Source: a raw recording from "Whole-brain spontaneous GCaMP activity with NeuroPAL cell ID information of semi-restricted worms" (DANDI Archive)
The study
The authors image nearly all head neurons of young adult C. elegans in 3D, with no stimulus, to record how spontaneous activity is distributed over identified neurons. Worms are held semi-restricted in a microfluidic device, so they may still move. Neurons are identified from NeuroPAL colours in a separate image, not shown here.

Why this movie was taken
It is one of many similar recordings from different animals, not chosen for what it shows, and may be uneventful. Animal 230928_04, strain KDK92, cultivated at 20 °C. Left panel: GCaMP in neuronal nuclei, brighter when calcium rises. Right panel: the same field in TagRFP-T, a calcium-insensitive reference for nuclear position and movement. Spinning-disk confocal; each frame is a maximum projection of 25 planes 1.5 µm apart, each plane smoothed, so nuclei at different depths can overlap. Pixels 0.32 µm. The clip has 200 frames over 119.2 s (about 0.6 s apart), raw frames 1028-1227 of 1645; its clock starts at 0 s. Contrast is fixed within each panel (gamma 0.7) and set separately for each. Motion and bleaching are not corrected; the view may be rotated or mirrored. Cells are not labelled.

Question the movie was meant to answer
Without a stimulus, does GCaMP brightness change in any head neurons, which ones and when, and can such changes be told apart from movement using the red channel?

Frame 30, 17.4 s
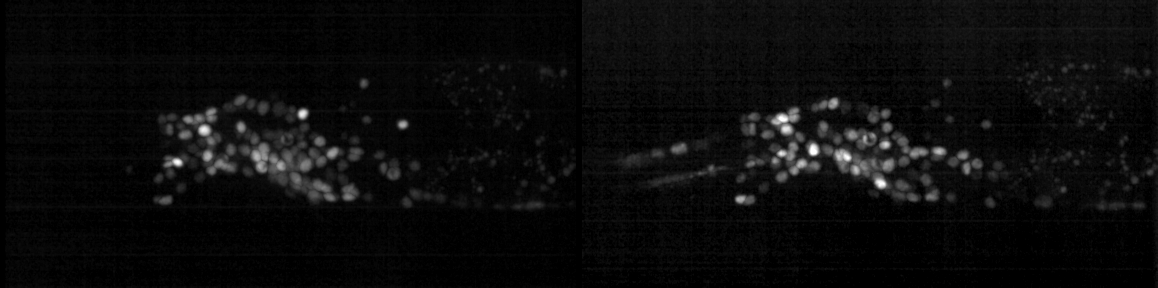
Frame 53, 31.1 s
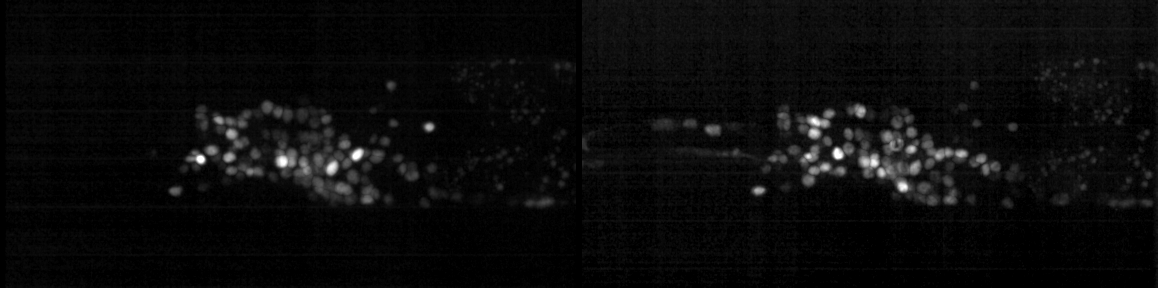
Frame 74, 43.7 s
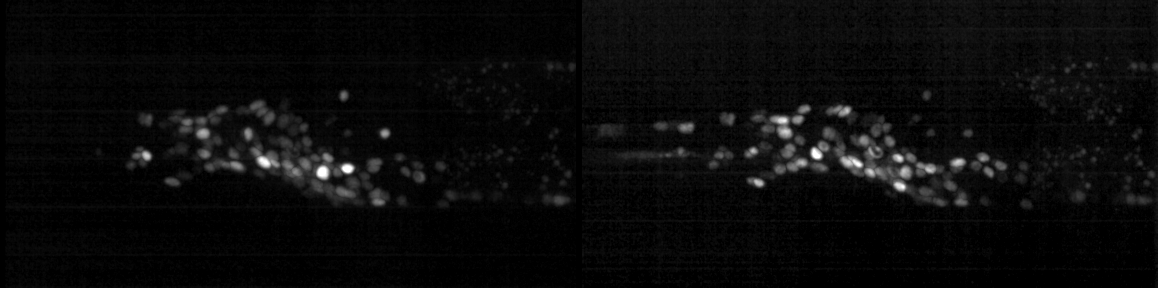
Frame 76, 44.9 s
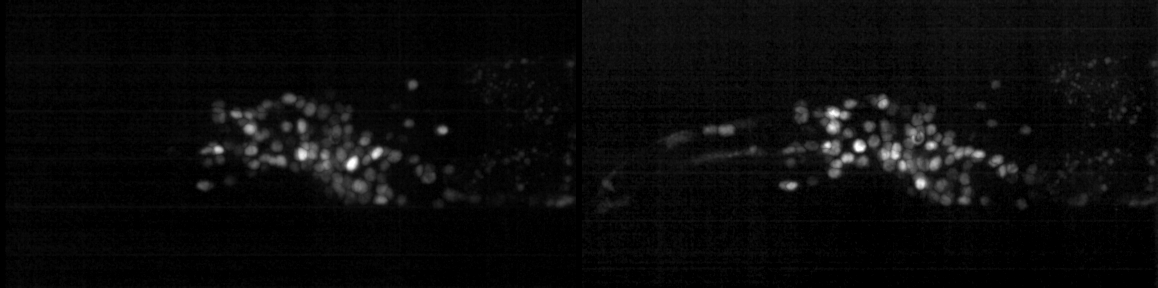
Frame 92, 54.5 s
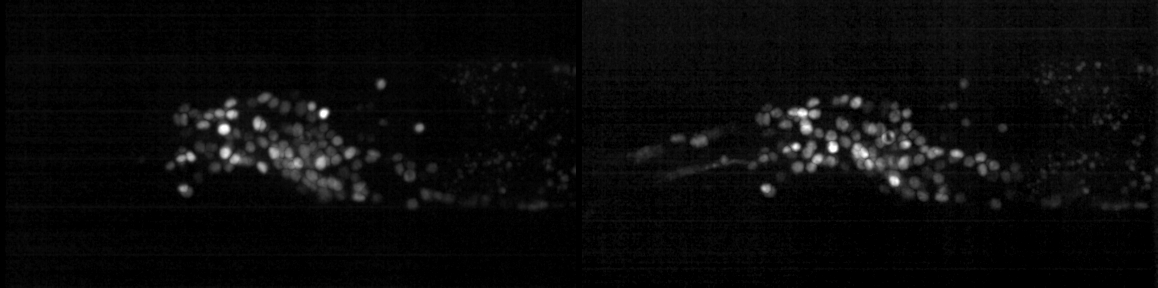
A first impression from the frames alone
Both complete active states run through the same movement script and begin to decay around an abrupt head withdrawal. Seen: the middle group switches on at about 17-22 s and again at about 60-67 s. Both times the same order follows: a pull-back, a sheared noseward stretch with the group still high, a near-still hold, then a very fast retreat (about 44-45 s and 87-89 s). The rear-middle neurons start to fall within a few seconds of that retreat (about 45-47 s and 89-90 s). The two fast retreats are about 43 s apart. The notes asked whether the group starts a retreat; the repeated feature is at the end, where the fast withdrawal precedes loss of activity. Inference: the state may be a multi-step programme whose final withdrawal, or the sensory feedback from it, helps end it; or both may come from a common upstream switch. Two repeats cannot show a rule.

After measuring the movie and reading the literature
Worm brain state ends near a head jerk
In one worm, both complete bouts of activity in a set of head neurons ended around a sudden backward head movement, but in four other worms most such jerks came and went without ending the bout, so the jerk alone is unlikely to be what ends it; what does was not tested.

Untested first: neuron identities, body movement, unclipped traces, a shuffle test over many state ends and any passive displacement of the head were not available or not run. Any causal statement here is inference.

Seen: in one worm, a middle nucleus (A) and two rear-middle nuclei (B, C) pass through two complete high states, about 22-44 s and 68-95 s. In 2 of 2, a held head posture is followed by an abrupt tailward jump of 12.3 and 12.7 um, at up to 10.7 um/s (44.3 s) and 9.0 um/s (87.5 s), with the head shear flipping sign. These are the two fastest tailward steps in the clip. The first hold is near-still, the second only slow.

The finer timing is unsafe. The bright nuclei are clipped and are maximum projections of 25 planes, so decay onset is partly hidden. C's dimming at the first retreat is mostly common to red. B's ratio falls only several seconds later. A goes the other way: its ratio is 12-16% lower 1.2 s after both retreats, and before retreat 1 its clipped area was already shrinking. The opening pull-back differs between the states.

The rule that a withdrawal ends the state is not supported elsewhere. In four other animals, 1 of 23 fast tailward steps made during comparable high states was followed by a fall of over a quarter of range, with jerks up to 37.8 um/s passing without one. That score passes only one of the main movie's own two retreats; relaxed to pass both, it gives 4 of 23. One animal (other4) fits, its decline steepening from its only fast step. Groups were matched by activity only.

What fits best, at about 55%, is a common upstream switch from a reversal-like state to a turn. A ventral nucleus (E) ramps about twofold, with flat red, from 6.6 and 9.0 s before the retreats, so in 2 of 2 some neural change comes first. Against this, E peaks again near 108 s without a state end, and the turn-like cells differ: a ventral one comes on at retreat 2 only, and a dorsal one 3.6 s and 16 s after the retreats. Chance alignment of frequent jerks with slow state ends stays possible (22%).

The nearest paper opened, PMC8439659, already shows long reversals culminating in deep ventral bends at AVA's peak; PMC7338056 gives feedforward reversal-to-turn sequences with AIB ramping; PMC13661047 gives matching clusters. What is left as new is small: one unidentified ramping nucleus, twice, in one worm. The clip is 200 of 1645 frames, so other endings lie outside it. The source is unpublished.

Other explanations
1. Chance alignment of frequent jerks with slow state ends, about 22%. For: 1 of 23 steps elsewhere (4 of 23 relaxed) is followed by a fall, and in the main clip 42% of all high-state moments meet the stricter criterion. Against: both ends coincide with the two fastest tailward steps of this clip, each after a held posture.
2. The withdrawal, or feedback from it, ends the state (first reader), about 10%. For: A's ratio is 12-16% lower 1.2 s after both retreats. Against: 22 of 23 steps elsewhere (19 of 23 relaxed), up to 37.8 um/s, without such a fall; E's ramp and A's falling clipped count precede the retreat. Not excluded for a special kind of withdrawal, and no perturbation exists.
3. Projection, clipping or registration artefact, about 8% as a full explanation. For: red in C drops 26-35% at the retreats, clipping hides early decay, and maximum projection lets neighbours overlap. Against: A and B ratios later fall to 0.59-0.68. It does explain C's first abrupt drop, so the 'within seconds' timing is unsafe.

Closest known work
Nearest: PMC8439659 (opened in passages). Population imaging in moving worms; AVA is active in backward locomotion, and its exemplar has long reversals culminating in deep ventral bends that coincide with AVA's peak. Same: a long command-like state ends in an abrupt posture change. Differs: freely moving, AVA labelled. Left as new: only the semi-restrained form and an unidentified ventral nucleus ramping before 2 of 2 withdrawals.
PMC7338056 (opened in passages): reversal-to-turn transitions by feedforward excitation with mutual inhibition; AIB ramps during reversals, faster before turns. Same: a ramp before the transition. Differs: identified neurons, freely moving, optogenetics.
PMC13661047 (opened in passages): anti-correlated AVA and RME clusters, plus SMDD and SMDV. Same: the layout resembles A/C against D/N1. Differs: stimulus-driven and paralysed.
PMC7014571 (abstract seen only): slow population dynamics control faster motor neuron oscillations.
PMC8570696 (abstract seen only): RIM stabilises forward runs and reversals.

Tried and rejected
Registering the pipeline on two other movies in one call gave no printed output, so I ran one movie per call at half resolution; a check processed other3, and other2's file came from a check. Nuclei (122,262) and (44,380) looked strongly modulated but sit on near-zero red: tracking artefacts. Nucleus (84,253) rose from 40.7 s in event 1 only, where a second bright nucleus passes beside it. B's lone transient at 104-112 s is against a strict A/B/C group, unless it is a neighbour; raw frames show two bright nuclei there. A neuron in other4 dropping to zero at 60 s was lost tracking. No call remained for the re-check, so the untested items stay untested.

